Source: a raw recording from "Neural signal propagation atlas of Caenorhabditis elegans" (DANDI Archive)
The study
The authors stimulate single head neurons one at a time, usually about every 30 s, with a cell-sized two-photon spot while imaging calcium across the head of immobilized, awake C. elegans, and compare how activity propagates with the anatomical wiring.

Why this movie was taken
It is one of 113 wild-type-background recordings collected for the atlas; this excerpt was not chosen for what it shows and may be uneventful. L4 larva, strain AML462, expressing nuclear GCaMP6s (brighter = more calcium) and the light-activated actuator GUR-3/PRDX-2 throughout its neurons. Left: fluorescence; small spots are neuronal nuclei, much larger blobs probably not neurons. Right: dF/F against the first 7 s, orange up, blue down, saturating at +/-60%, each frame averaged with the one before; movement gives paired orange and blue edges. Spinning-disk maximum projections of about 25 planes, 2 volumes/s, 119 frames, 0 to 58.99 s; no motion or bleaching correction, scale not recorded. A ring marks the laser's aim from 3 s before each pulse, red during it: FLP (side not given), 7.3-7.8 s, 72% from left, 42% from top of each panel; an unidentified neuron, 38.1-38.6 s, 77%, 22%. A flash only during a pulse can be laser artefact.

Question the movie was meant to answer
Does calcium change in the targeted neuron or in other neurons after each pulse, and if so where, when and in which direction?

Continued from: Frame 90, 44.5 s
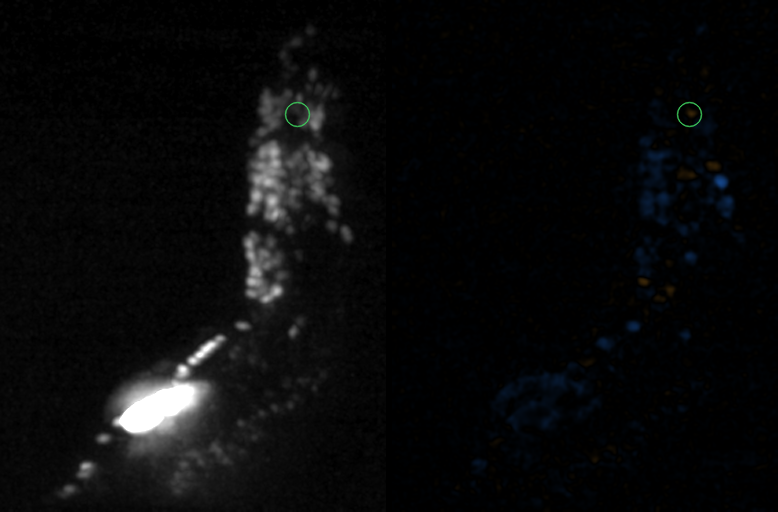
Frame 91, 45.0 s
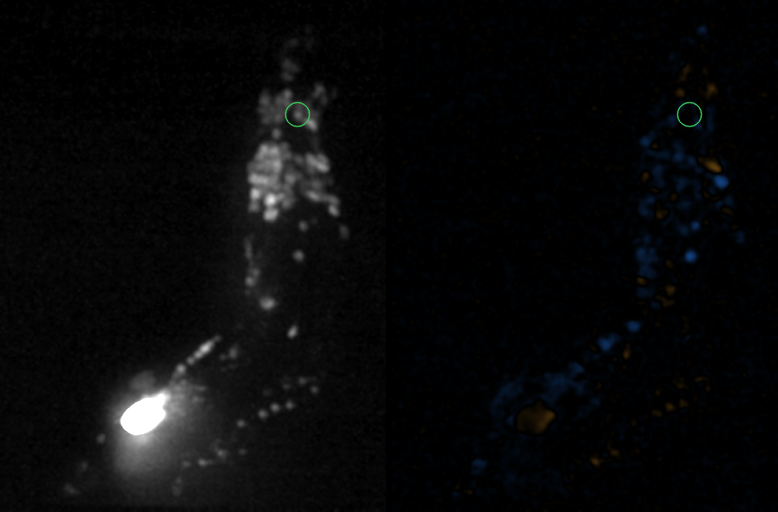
The worm's tissue has probably shifted in depth again, and no neuron shows a convincing new calcium rise. The large body's core turns above baseline while its surroundings stay low, the row across from the nerve cord lifts, and the cord string with the nucleus leading into it stays below baseline. A similar pattern was seen at 36.5 s, around 15 and 20.5-21.5 s, and more weakly at 4.0 s before any pulse, so these repeated small movements, such as a tilt or contraction, are not tied to stimulation. Genuine calcium entry into the large body, if it is gut, remains possible.

The second target loses its faint trace about 7 s after its pulse, so that trace was flicker rather than a late response. A few nuclei anterior to it rise slightly, but so weakly and alongside the shift that spread from the target cannot be inferred.

The low ganglion-edge nucleus has an adjoining gain that is now stronger, so the shift may contribute locally, but the nucleus was low before this shift and in both depth phases. The isolated nucleus behind stays low, and the retrovesicular gains are almost gone.

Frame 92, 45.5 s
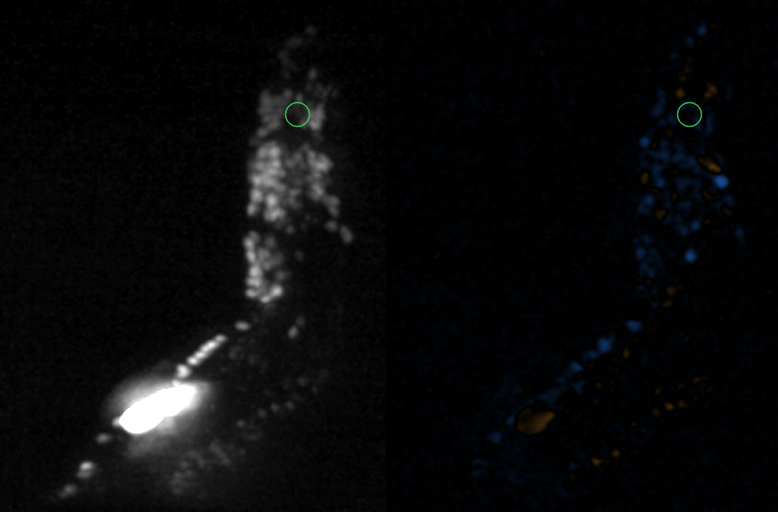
The head network is quiet, and the tissue shift described at 45.0 s is holding rather than deepening. The large body's core stays above baseline, the row across from the nerve cord keeps a weaker lift, and the cord string with its leading nucleus remains low. The averaging shares one volume between these two frames, so this is only partly independent evidence, but it still fits displacement better than simultaneous gut activation and motor neuron silencing. The loss around the large body has mostly cleared, as it would if that part came from sampling.

The second target sits at or slightly below baseline more than 7 s after its pulse, still without a late response. The small gains anterior to it do not grow, so they give no support for spread.

The ganglion-edge nucleus stays low beside a now smaller gain, and the isolated nucleus behind also stays low. The putative retrovesicular group is full only because of depth phase; a faint trace of its earlier calcium tail remains at its back.

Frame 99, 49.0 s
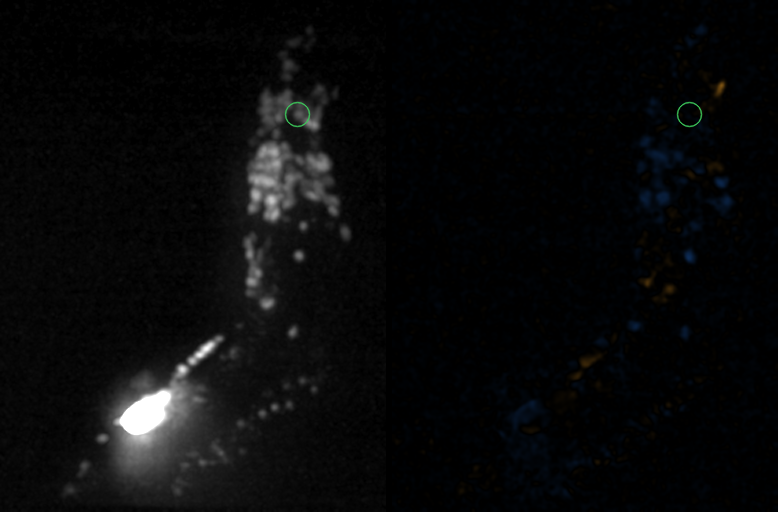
The worm's tissue has probably shifted back the other way, and the second target shows no response about 10 s after its pulse, its nucleus still near baseline. The nerve cord string swings from below to above baseline, clearest at 47.5-48.0 s and partly gone by 49.0 s. The large body loses its core gain and becomes diffusely low, while the row across from the cord settles. This reversed pairing favours movement through the sampled depths over renewed motor neuron firing. Small gains at the back of the putative retrovesicular group come with it, so a new calcium bout there is not established.

The ganglion-edge nucleus climbs back from its low at 43-46.5 s and recovers much of its deficit by 49.0 s. The smooth return over several seconds, in both depth phases, resembles a slow calcium recovery more than a jump in position. The isolated nucleus behind stays low.

One spot at the outer edge of the anterior ganglion strengthens from 48.0 to 49.0 s. It could be a late or spontaneous calcium rise, but its narrow shape and the concurrent shift also allow displacement.

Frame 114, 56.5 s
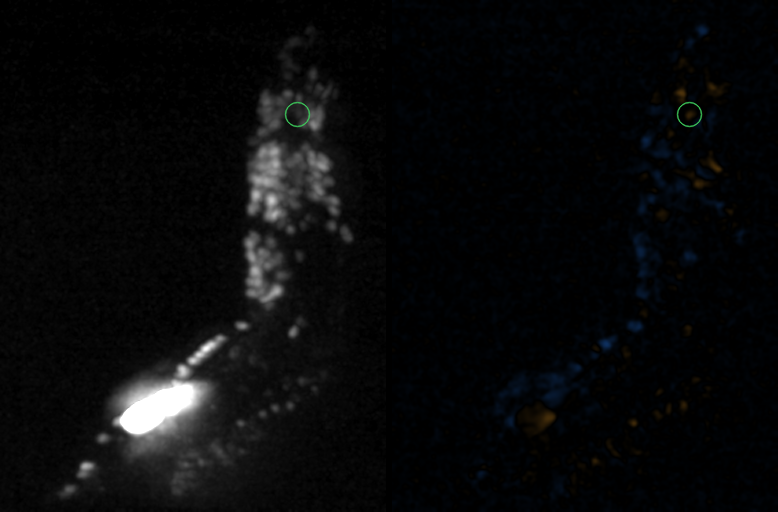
The worm's tissue keeps shifting back and forth through the sampled depths, and no neuron shows a lasting new calcium rise. The large body's core and the row across from the nerve cord rise at 51.5 s as the cord string dips. The pattern reverses by 53 s, then the core and row rise again at 55-56.5 s and the string is low at 56.5 s. Such repeated reversals suit small body or gut-region movements better than alternating gut and motor neuron activity, though their driver is unseen.

The ganglion-edge nucleus returns smoothly to its starting brightness by about 55 s, completing a decrease and recovery that ran across several of these shifts. A slow fall and return of calcium in one cell would explain that.

The second target gains a faint trace at 55-56.5 s, 17-18 s after its pulse. It comes with the shift and resembles earlier flicker, so it is not evidence of a late response. The anterior ganglion spot weakens after 49 s without growing, which argues against a sustained calcium rise. The small retrovesicular gains also vanish, leaving that group slightly low, so the earlier calcium bouts have probably ended; drift or bleaching could explain the deficit.

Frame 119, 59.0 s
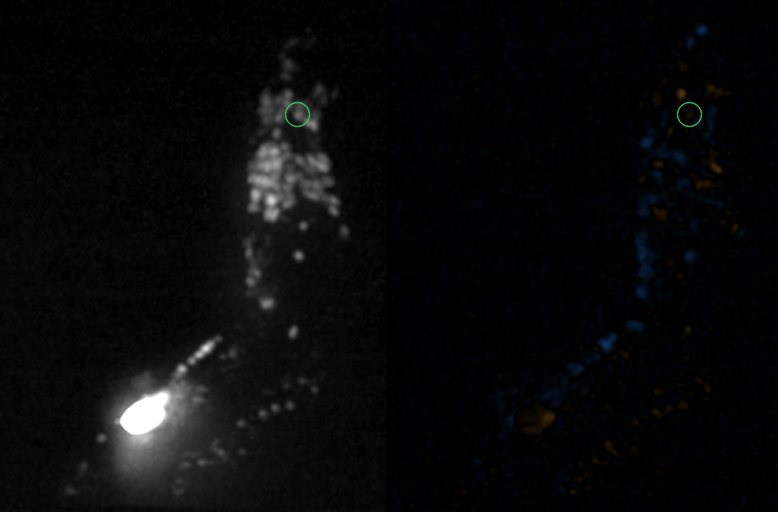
The head network ends the recording quiet, with no neuron making a lasting calcium rise and the tissue still moving slightly. The large body's core and the row across from the nerve cord lose their gain by 58.0-58.5 s and partly regain it at 59.0 s. The cord string eases toward baseline and then dips again. That fast, reversible pairing still suits displacement. The putative retrovesicular group, however, stays low throughout, so a slower loss from bleaching, drift or reduced activity probably underlies it. The ganglion-edge nucleus holds near its starting brightness.

The second target keeps a trace of only a few percent that does not grow about 20 s after its pulse, so no late response developed.

Over the whole movie, FLP's modest rise is the only probable response in a targeted neuron. One retrovesicular spot and one anterior ganglion nucleus rose within about 3 s of that pulse, but the strongest event, in a second retrovesicular neuron beginning 12-13 s after it, may well have been spontaneous. One ganglion-edge nucleus rose and then fell below its start, a fall under way before the second pulse. With one pulse per target, neither spread nor inhibition can be established.

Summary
The worm's head neurons mostly signal with graded voltage changes that admit calcium, which nuclear GCaMP6s reports over seconds. Before stimulation they showed no sustained change, and the whole-group flicker every half second came from alternating depth sampling. After the 7.3 s pulse, FLP probably rose modestly, by about 10-30%, clearest at 10.0-11.5 s and close to baseline by 24-25 s.

One spot in the putative retrovesicular ganglion rose from 8-9 s and stayed weakly up until about 50 s. An anterior ganglion nucleus stepped up at 10.0 s and was highest at about 17-23 s. A second retrovesicular neuron gave the strongest event: it began near 20 s, climbed steeply at 21-22 s, at least doubled by 25-26 s and declined slowly, leaving only traces by 45 s. A nucleus at the edge of the main ganglia rose by about two thirds at 28-31 s, fell to roughly half its starting brightness at 43-46.5 s and recovered by 55 s.

The second target, pulsed at 38.1 s, made no sustained rise. Small tissue shifts, seen even before stimulation, repeatedly raised the large body together with the row across from the cord, often as the nerve cord string dipped. Many ganglion nuclei drifted slightly low, and the retrovesicular group ended below baseline.

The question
The movie answers this partly. FLP probably increased its calcium after its pulse (8.5-13.0 s, fading by 24-25 s), although an overlapping nucleus or a tissue shift at 10.0-10.5 s could contribute. The second target brightened at 38.0-38.5 s together with empty background, as stray laser light would, was near baseline by 40.0 s and showed only passing traces later, so no response was detected.

Elsewhere, the retrovesicular spot that rose from 8-9 s and the anterior ganglion nucleus that rose at 10.0 s are the best candidates for spread from FLP; the second had a smaller lift before the pulse. The larger retrovesicular rise began 12-13 s after the pulse and may be spontaneous. The best candidate for a decrease is the ganglion-edge nucleus, whose fall steepened 2-3 s after the second pulse but had already begun by 33-36 s. Other low nuclei allow drift, bleaching or displacement. One pulse per target cannot separate evoked from spontaneous activity.

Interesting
1. The strongly active retrovesicular neuron rose over about 4-5 s and declined for about 20 s. This could be a spontaneous bout in a motor neuron or interneuron, or slow peptide drive after FLP. I am confident of the rise, not of its cause or the cell's identity. Repeated FLP pulses, mock pulses, NeuroPAL identification and *unc-31* mutants would test this.

2. The ganglion-edge nucleus swung from well above to well below its start in both depth phases while its neighbours stayed in place. A slow spontaneous cycle, or a bout followed by inhibition, would fit; I am fairly confident that calcium changed, less so that none of it was a depth shift. A calcium-insensitive red marker and repeated second-target pulses would separate these.

3. The large body's core and the row across from the cord rose together (4.0, 15.0, 20.5-21.5, 36.5, 45.0, 51.5, 55-56.5 s), and the cord string often, but not always, dipped with them. Gut or body-wall contraction could tilt the tissue. It began before stimulation, so the laser did not start it; its driver is unknown. Muscle or gut calcium imaging beside a red marker would separate movement from activity.

